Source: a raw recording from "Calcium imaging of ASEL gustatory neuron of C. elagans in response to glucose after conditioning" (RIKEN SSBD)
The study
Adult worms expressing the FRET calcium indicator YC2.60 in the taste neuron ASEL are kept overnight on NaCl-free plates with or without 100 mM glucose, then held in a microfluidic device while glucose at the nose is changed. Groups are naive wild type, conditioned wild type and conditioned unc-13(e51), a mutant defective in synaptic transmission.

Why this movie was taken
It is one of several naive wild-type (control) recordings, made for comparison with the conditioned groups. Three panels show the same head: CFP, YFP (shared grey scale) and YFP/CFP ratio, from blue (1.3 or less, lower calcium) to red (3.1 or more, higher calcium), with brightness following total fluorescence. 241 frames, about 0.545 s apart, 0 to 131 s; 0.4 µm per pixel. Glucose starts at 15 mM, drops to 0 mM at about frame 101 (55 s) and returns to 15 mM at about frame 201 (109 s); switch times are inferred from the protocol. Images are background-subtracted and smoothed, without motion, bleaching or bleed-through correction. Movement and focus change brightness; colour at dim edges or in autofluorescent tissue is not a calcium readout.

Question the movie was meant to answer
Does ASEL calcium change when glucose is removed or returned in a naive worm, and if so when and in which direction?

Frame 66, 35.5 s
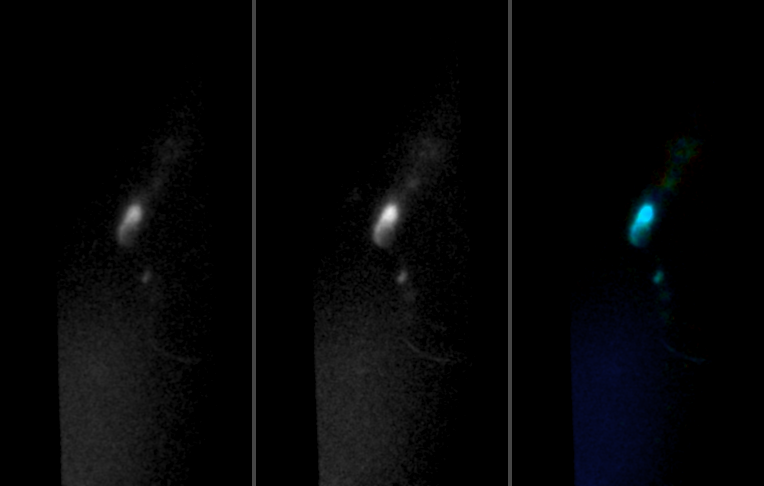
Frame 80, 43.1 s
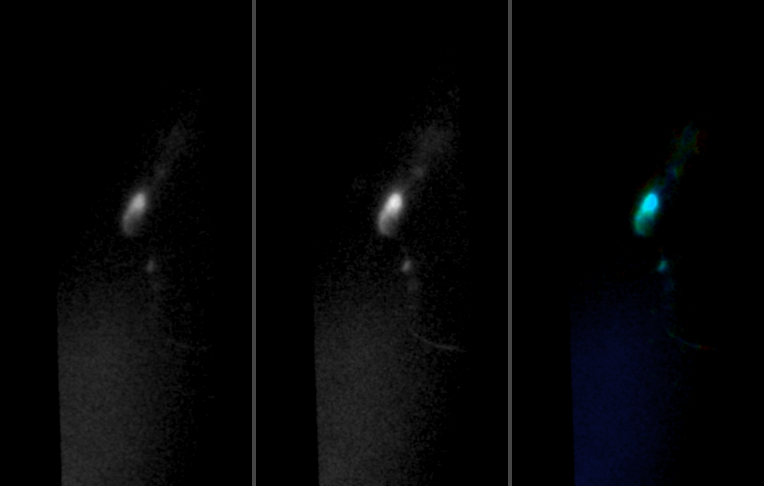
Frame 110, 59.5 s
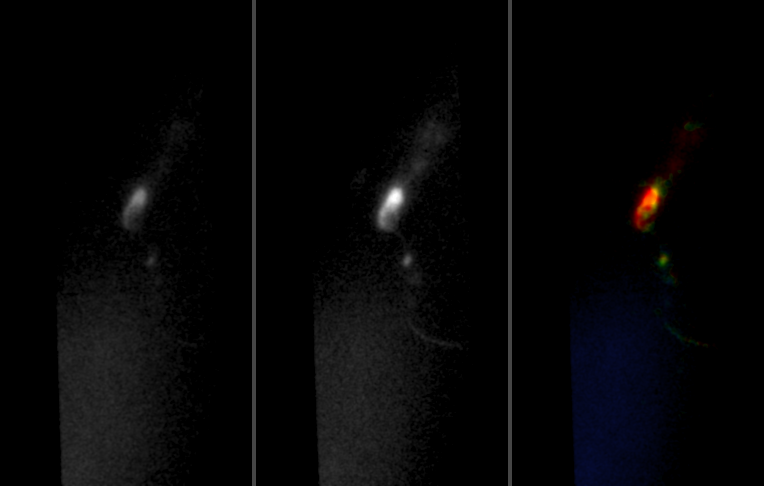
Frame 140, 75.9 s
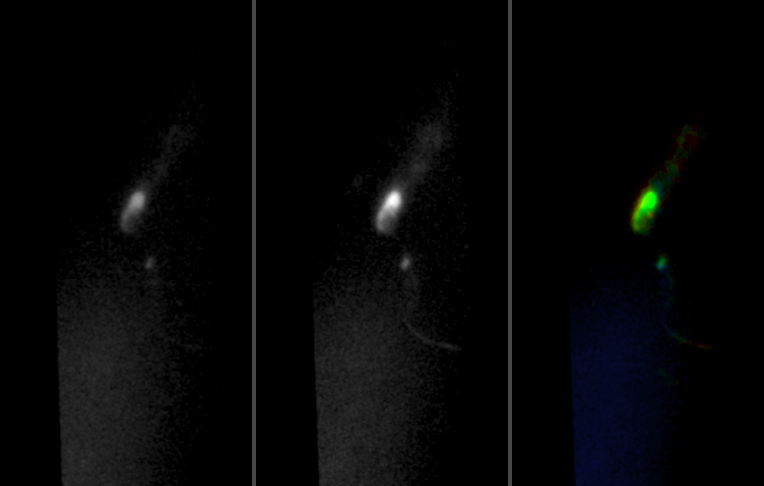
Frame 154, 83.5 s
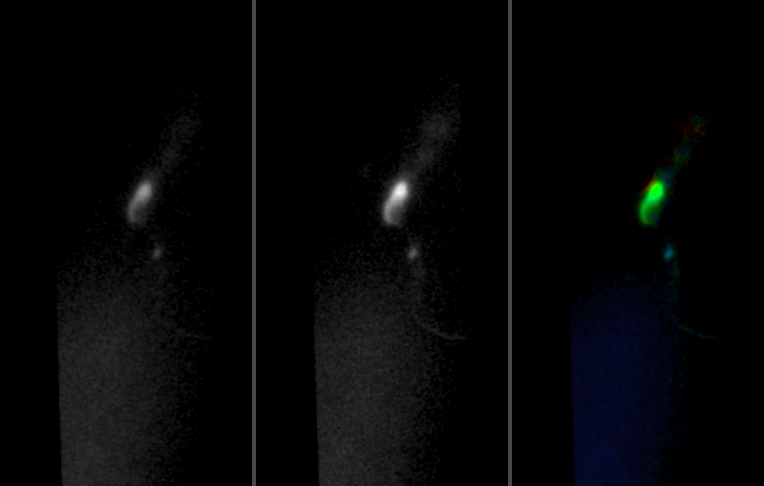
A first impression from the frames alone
ASEL loads with calcium when glucose is removed, opposite in sign to its known salt-ON response. Seen: the soma YC2.60 ratio jumps from about 1.9 to 3.0 between 54.6 and 56.2 s. CFP dims as YFP brightens, the tissue haze does not change, and the neurites rise too. Established: ASEL is excited by NaCl increases. Inference: glucose suppresses ASEL, so its removal releases depolarisation. A salt-ON cell may therefore carry an OFF signal for sugar through a different input to the same cGMP pathway. My notes record that three other naive worms surge at the same time and that a conditioned unc-13 worm also surges, so classical synaptic input is probably not required. Loss of about 15 mOsm, flow, or an unintended salt difference between the two solutions could mimic a glucose effect.

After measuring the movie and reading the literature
Salt-tasting worm neuron fires when glucose is removed
When glucose is due to be washed away from a worm's nose, calcium in a taste neuron best known for detecting rising salt jumps within about two seconds, a real effect that the study's own paper already reports.

The movies contain no mock switch, so they can show that ASEL calcium rises at the switch but not, alone, that glucose is the cause.

What is seen is firm. In this naive worm the YC2.60 ratio sits at 1.69 ± 0.04, begins to climb at frames 100-101 and reaches 2.94 by frame 104. CFP falls by a third as YFP gains 18%, the tissue haze stays flat, and never-clipped pixels give the same change. The spot and strand rise with the soma. These are single-plane recordings, not projections or averages, and frame-by-frame background subtraction or smoothing could not move the two channels in opposite directions.

It repeats in 4 of 4 naive worms and in 1 of 1 conditioned unc-13 mutant, each crossing a quarter of its rise at frame 102; random shifts of the traces do not match this (p = 0.00005). One of six movies, conditioned wild type 12, is ambiguous: it starts early and rises more at frame 122. Unswitched rises also reach +33% in naive 5 and +22% in naive 11. The head moves a little more than usual at the switch in several worms, which keeps a pressure effect alive, but the return switch gives no comparable rise in any of the six movies. Much of the decay, 77% in the main worm, precedes the return of glucose.

So the first reader's observation is confirmed. An OFF signal for sugar, opposite in sign to the neuron's salt response, is supported by the movies with the paper. Suppression by glucose followed by release, and a second input to the cGMP pathway, are untested. Independence of classical synapses rests here on one conditioned mutant. The osmotic worry is mostly met by adjustment to 350 mOsm with glycerol, but that could make glycerol rise as glucose falls; I found no control for it. A salt difference is unlikely, since ASEL is reported to respond little to sodium after NaCl-free growth.

Nothing here is new. PMC10503759, found by search and opened, is the source. Its abstract states that ASEL activity increases when glucose decreases. Its Results report this in 14 naive, 13 conditioned and 12 conditioned unc-13 worms, with ASER not responding, and say synaptic transmission is not required, with a neuropeptide caveat. Its Discussion draws the opposite-sign comparison with sodium. I could not view Fig 2C or 2D; the text and caption indicate that they plot this response. Only the neurite signal and the single-worm timing go beyond it. This is the movie's intended result, correctly read, so interest is low.

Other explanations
(1) Flow, pressure or movement at the valve: head movement at the switch is seen in some worms; against it, no comparable rise at the return switch (6 of 6) and ASER reported unresponsive. A one-way valve effect is not excluded; 5%. (2) Glycerol ON: osmolarity was set to 350 mOsm with glycerol, so if both solutions were matched, glycerol rises as glucose falls; I found no control for it in the passages read; 5%. (3) Osmotic drop: largely countered by that adjustment, assuming it applied to both solutions; 3%. (4) Salt difference: same stated buffer, and ASEL is said to respond little or not at all to Na+ after NaCl-free growth; 2%. (5) Motion, focus, clipping or processing artefact: reciprocal channels, flat haze, unclipped pixels and replication; under 1%. (6) Coincident spontaneous events: shift p = 0.00005; under 1%. (7) Synaptic relay: the unc-13 worm still responds (1 of 1); peptide or electrical relay remains open.

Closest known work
PMC10503759 (opened) is the nearest: same experiment, indicator, neuron, groups, direction, unc-13 result and opposite-sign argument. What is left is only the neurite signal (the paper analyses the cell body) and single-worm timing, neither a new conclusion. Not opened, abstract or listing only: PMC6401061 (ASEL all-or-none depolarisation to NaCl), PMC6333676 (ASEL/ASER and NaCl), PMC8429449 (ASE salt plasticity), PMC6066330 (ASJ ON and OFF responses to nitric oxide; analogy only).

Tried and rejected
Clipping, repeated frames, soma-area change and tissue-haze change. Chance timing. Soma-only signal: other parts rise too. Glucose return as sole cause of recovery: rejected for the main worm (77% recovered beforehand). A clean lock to the switch in all six movies: rejected, conditioned WT 12 fails. Raw-data processing: single-plane two-channel movies, not projections or averages; per-frame background subtraction and smoothing act on each frame and could not make opposite steps in the two channels beside flat haze, though the main and comparison movies are the archive's chosen recordings and my values come from 8-bit display. Three further searches found no separate report of ASEL sugar OFF signalling.

